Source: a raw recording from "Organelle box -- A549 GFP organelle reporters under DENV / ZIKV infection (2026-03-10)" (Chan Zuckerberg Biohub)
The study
Live A549 human lung adenocarcinoma cells, each well carrying one GFP-tagged organelle marker, were imaged in 3D every 6 h on a spinning-disk confocal, in two uninfected control wells, a Dengue-virus well and a Zika-virus well.

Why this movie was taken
It is one of 16 fields of Zika well D5 with this marker, part of a systematic collection; it was not chosen for what it shows. Left panel: GFP-tagged G3BP1, a marker for stress granules, as the archive's maximum projection, which may not span the cells' whole depth. Right panel: label-free phase of the same field, one plane, reconstructed from brightfield. Scale 0.353 µm per pixel. Four frames, at 0, 6, 12 and 18 h after the first; filming began a few hours after virus was added, exact delay and dose not given. No channel reports which cells are infected. Cells can move, divide or detach unseen between frames. GFP is shown at fixed contrast with gamma 0.7, and the brightest parts can saturate; bleaching, drift and focus are not corrected. Fields of one well may overlap and are not independent replicates.

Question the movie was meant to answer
Do the distribution and brightness of G3BP1, and the shape and number of the cells, change over 18 h in a Zika-infected well, and if so when and in which cells?

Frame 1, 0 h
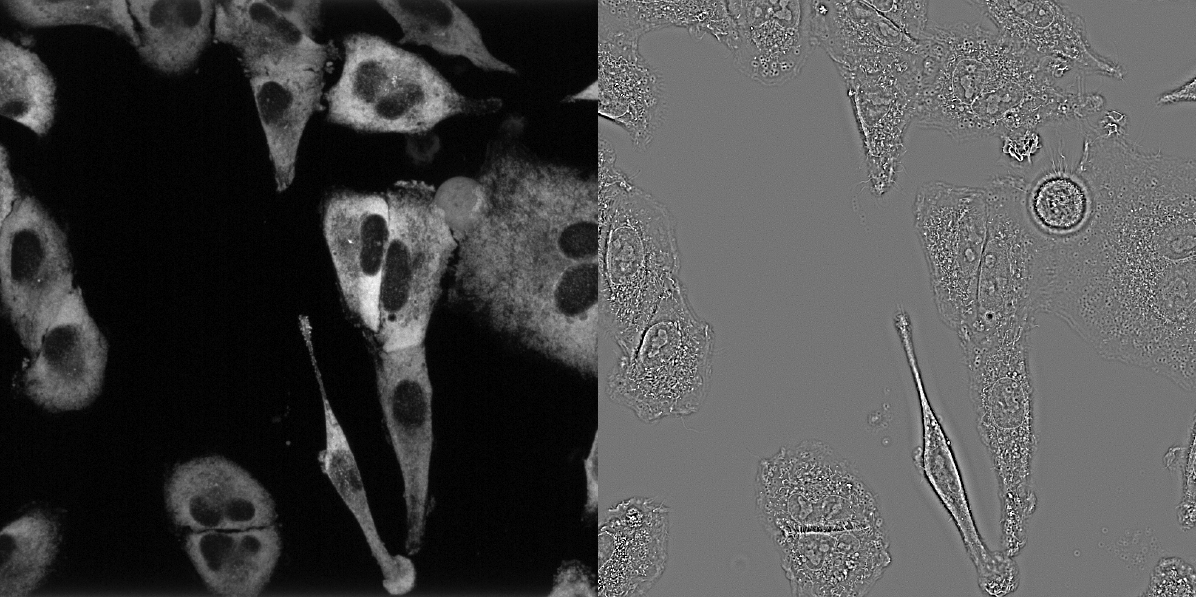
G3BP1 is mostly dispersed through the cytoplasm, so these A549 cells show no widespread stress-granule response at the start of filming. G3BP1 is an RNA-binding protein. In stressed cells generally, phosphorylation of eIF2α stalls translation initiation, and mRNA released from ribosomes drives G3BP1 to condense into granules. Zika replicates on ER membranes and makes double-stranded RNA that can activate the kinase PKR, yet in other work it often blocks granule assembly and uses G3BP1 to support replication. The experiment therefore asks whether G3BP1 condenses, relocates or changes in amount, and whether cells survive.

Here G3BP1 fills the cytoplasm and is largely excluded from nuclei. The exceptions are a small cluster of puncta between the nuclei of one apparently binucleate cell, and a bright speck in one of the paired central cells. These could be small granules or other aggregates, and they do not identify infection. Brightness differs between neighbours, probably through tag expression and cell thickness.

The cells are sparse and mostly well spread, and phase shows intact nuclei with nucleoli. One round cell trails thin retraction fibres and has no dark nucleus, which fits mitosis, though a detaching cell remains possible. Two closely apposed cells with a straight shared border may be recent daughters.

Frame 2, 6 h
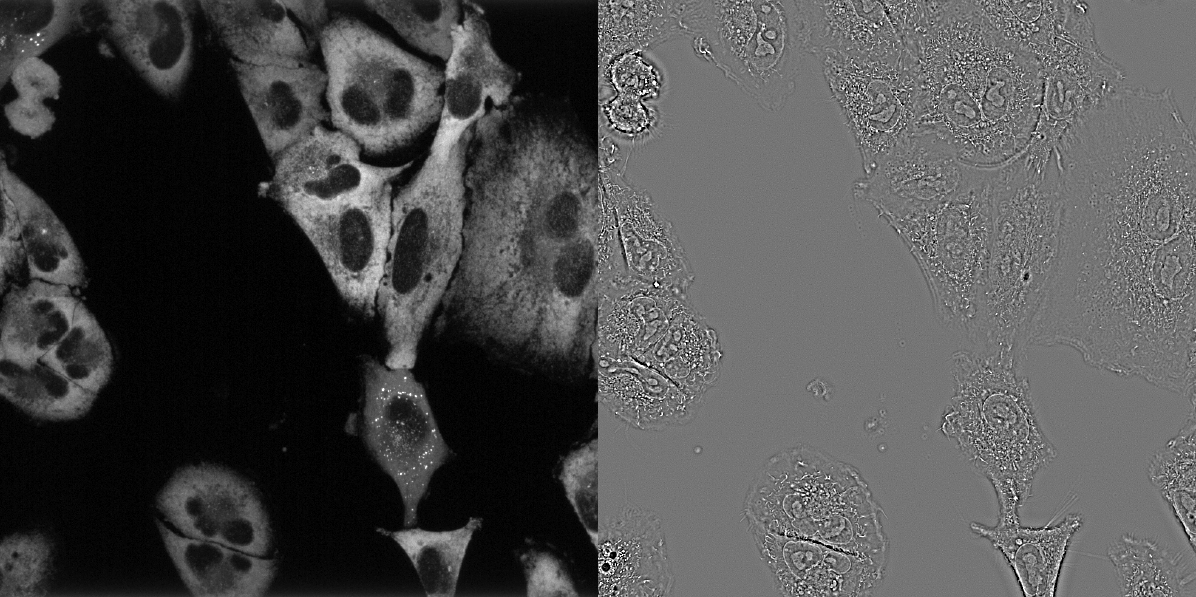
G3BP1 has condensed in two cells while staying dispersed in most, so any stress-granule response is cell by cell. The clearest case is the cell below the central pair, probably the one that was smooth at 0 h, which now carries dozens of bright puncta scattered around its nucleus. That pattern fits stress granules forming on mRNA released from stalled ribosomes. PKR sensing Zika RNA could be the trigger, but so could another stress, and infection is not reported. The cell is still attached, with an intact nucleus. A cell at the upper-left edge shows fewer puncta. A left-edge cell has only a single compact spot beside its nucleus, a pattern that uninfected A549 cells also show, so it does not count as a response.

The binucleate cell's small cluster has largely faded. A neighbour with a lobed nucleus has a similar tight cluster beside it, unlike the dispersed granules.

The earlier round cell is no longer seen; it may have respread or divided. Near the left edge, two round cells joined by a neck, with even G3BP1 and no large dark nuclei, are most likely finishing division. The central cells now pack more closely together, with no widespread cell loss.

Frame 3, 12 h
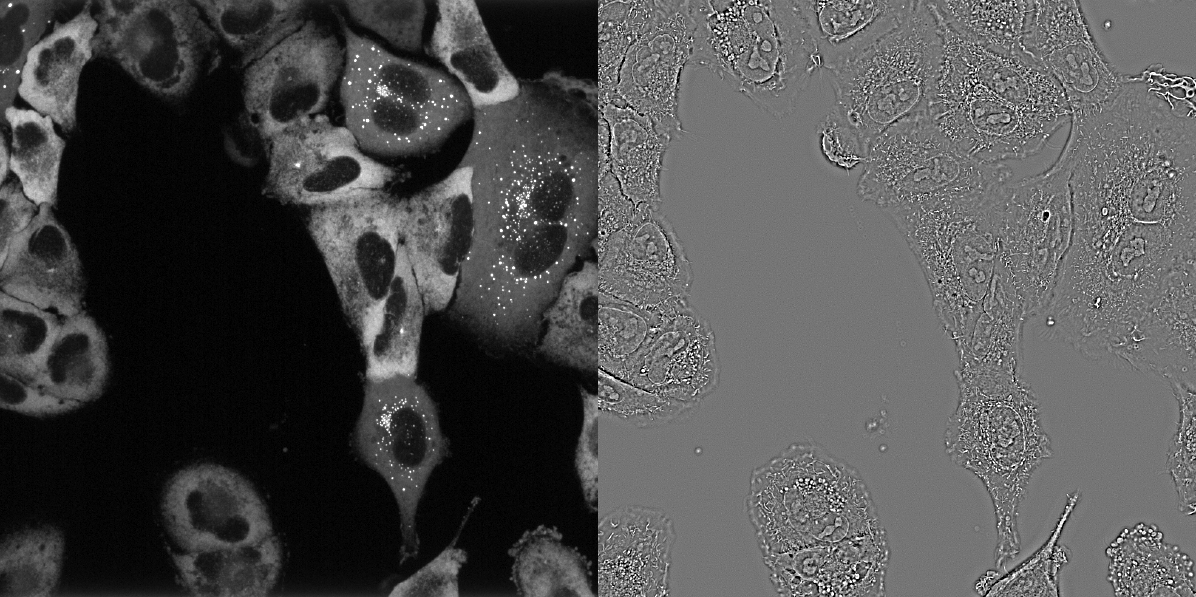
The stress-granule response has spread to more cells but is still cell by cell, and both earlier responders have kept it. The binucleate cell and the very large binucleate cell beside it, both mostly dispersed at 6 h, now carry many G3BP1 puncta, densest beside their nuclei. Their remaining cytoplasm is smoother. In the binucleate cell it is about a third dimmer while the field average barely falls, as expected if G3BP1 moved into granules, though lower total protein could add to this. The cell below the central group still has puncta, now gathered more on one side of its nucleus, and the dim upper-left edge cell still has a few large ones; whether they persisted or re-formed is unknown. Cells touching responders keep bright, dispersed G3BP1, which argues against a uniform stress. Staggered Zika sensing through PKR would fit, but infection is unmarked.

A second kind of change begins in an upper-left cell without granules. G3BP1 now concentrates beside its kidney-shaped nucleus, in the region that indents it and that was dimmer than the surrounding cytoplasm at 6 h, and small hollows empty of G3BP1 open around the nucleus. A Zika replication compartment with swelling ER could do this. Bright vesicles crowd nearby in phase, but uninfected cells can show those too.

Two spread cells lie near where the round pair was, supporting division.

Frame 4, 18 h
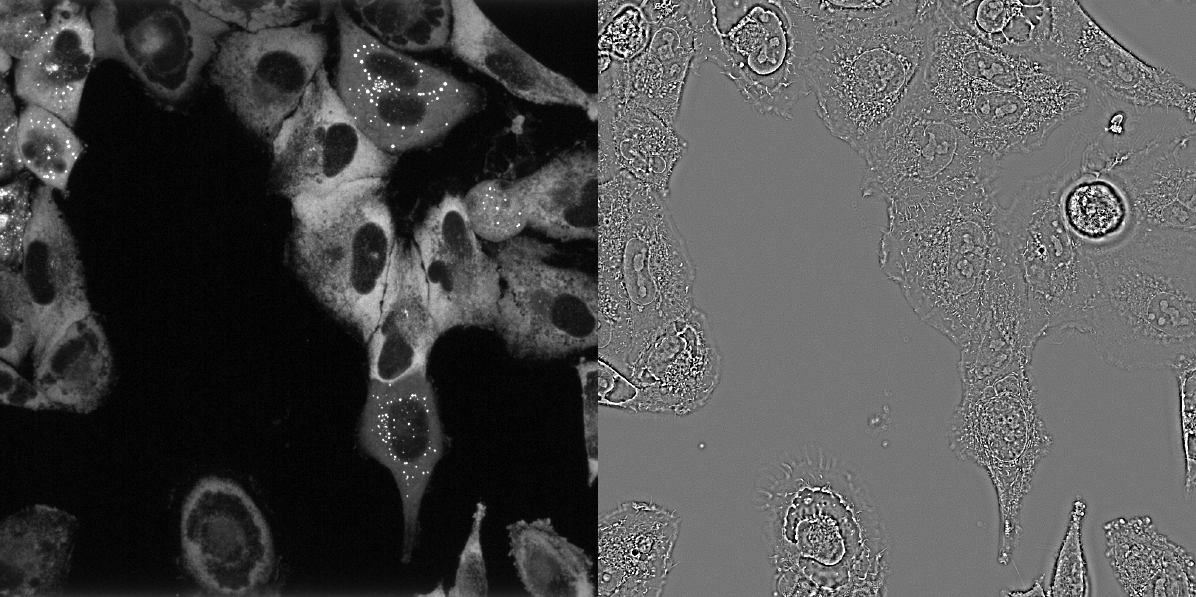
Some cells are now filling with vacuoles, while the stress-granule response reaches others. At least four granule-free cells contain large hollows empty of G3BP1 and sharply bounded in phase: the upper-left cell with the kidney-shaped nucleus, a cell at the top beside the binucleate cell, one low in the left-edge cluster, and the paired cell near the bottom. In that last cell a crescent-shaped vacuole wraps the nucleus and central cytoplasm, squeezing the rest of the G3BP1 into a ring. Zika is known to swell the ER into such vacuoles and to kill cells by a paraptosis-like route (PMC6971992), so infection is the likely cause, though it is unmarked. In the upper-left cell, G3BP1 beside the nucleus is now about twice as bright as in its outer cytoplasm, but not granular.

Both probable daughters of the earlier division now carry puncta, and a third cell at the edge holds bright clumps. The binucleate cell and the cell below the central group keep granules and remain spread, so granules alone do not mean imminent death. The binucleate cell's granules are somewhat fewer and scarcely larger, which does not show fusion.

The very large binucleate responder is gone. A refractile round cell about 20 µm across, with a few puncta, and a fragment with thin strands lie in its former area. It has probably rounded up, perhaps dying, though this could be another cell. Neighbours with dispersed G3BP1 have spread into the space.

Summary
G3BP1 binds RNA and normally stays dispersed in the cytoplasm. When stress stalls translation initiation, mRNA released from ribosomes can draw it into stress granules. Zika RNA can start this through PKR, although in other work the virus often suppresses granules (PMC6613768).

At 0 h G3BP1 was almost entirely dispersed. By 6 h one cell below the central group had dozens of puncta, and one at the upper-left edge had fewer. By 12 h the binucleate cell and the very large binucleate cell beside it had also condensed G3BP1, leaving a smoother and, in the former, clearly dimmer cytoplasm. By 18 h the response had reached the left-edge cluster, including two probable daughters of a division seen at 6 h, while many neighbours kept G3BP1 dispersed.

A second change ran alongside in cells without granules. At 12 h an upper-left cell gathered G3BP1 beside its kidney-shaped nucleus and began to form hollows. By 18 h at least four cells held large vacuoles, one of them with its G3BP1 squeezed into a ring.

Most responders stayed attached. The very large one was gone by 18 h, with a round, puncta-bearing cell in its former area, so it may have rounded up and be dying.

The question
The movie answers this partly. G3BP1 goes from dispersed at 0 h to granular in a growing minority of cells by 12 and 18 h. Two other fields of this well show the same rise by 12 h, while three fields from two uninfected wells show neither this rise nor such vacuoles through 18 h. Both changes therefore go with the infected well, but wells can differ in other ways and no marker shows which cells are infected.

Dispersed G3BP1 dims in some responders, which fits recruitment into granules. Slow dimming across the field also occurs in uninfected wells, and saturation and projection depth prevent measuring total protein. Shape changes are late: hollows from 12 h, large vacuoles and rounding at 18 h. Cell counts are unreliable across the edges, but the area covered by cells rises from about 32% to 43% by 12 h and slips to 40% at 18 h. The three uninfected fields keep growing over that last interval, by a fifth or more, so spreading or growth has probably stalled here.

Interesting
1. The first responder carries granules at 6, 12 and 18 h without rounding up. Its stress may be sustained, or granules may dissolve and re-form, as reported for hepatitis C virus (PMC4996823). Their presence is clear; continuity is unknown. Imaging every few minutes, with later staining for phospho-eIF2α and double-stranded RNA, would separate these.

2. The upper-left cell's nucleus was already indented at 6 h, when the region beside it was dimmer in G3BP1 than the surrounding cytoplasm. By 18 h that region is about twice as bright as the outer cytoplasm. Zika gathers ER into perinuclear replication compartments (PMC10754076), and G3BP1 is found with its replication complexes (PMC6613768), so this may be G3BP1 captured by virus; a thicker cell centre could add brightness. Lobed nuclei alone are not telling, since uninfected cells have them. Staining for NS3, double-stranded RNA and ER would test it.

3. In this field the clearly vacuolated cells lack granules, and the granule-bearing cells lack large vacuoles. Advanced infection may suppress granules, leaving them to cells infected later or to uninfected neighbours. In Zika-infected A549 cultures phospho-eIF2α appeared after 12 h, and many positive cells had no detectable envelope protein (PMC10653888); feline calicivirus can induce G3BP1 granules in uninfected bystanders (PMC8976915). The separation is only a handful of cells, and some granule-bearing cells in other fields seem to contain dark chambers, so scoring both features with an infection stain across all fields is needed.

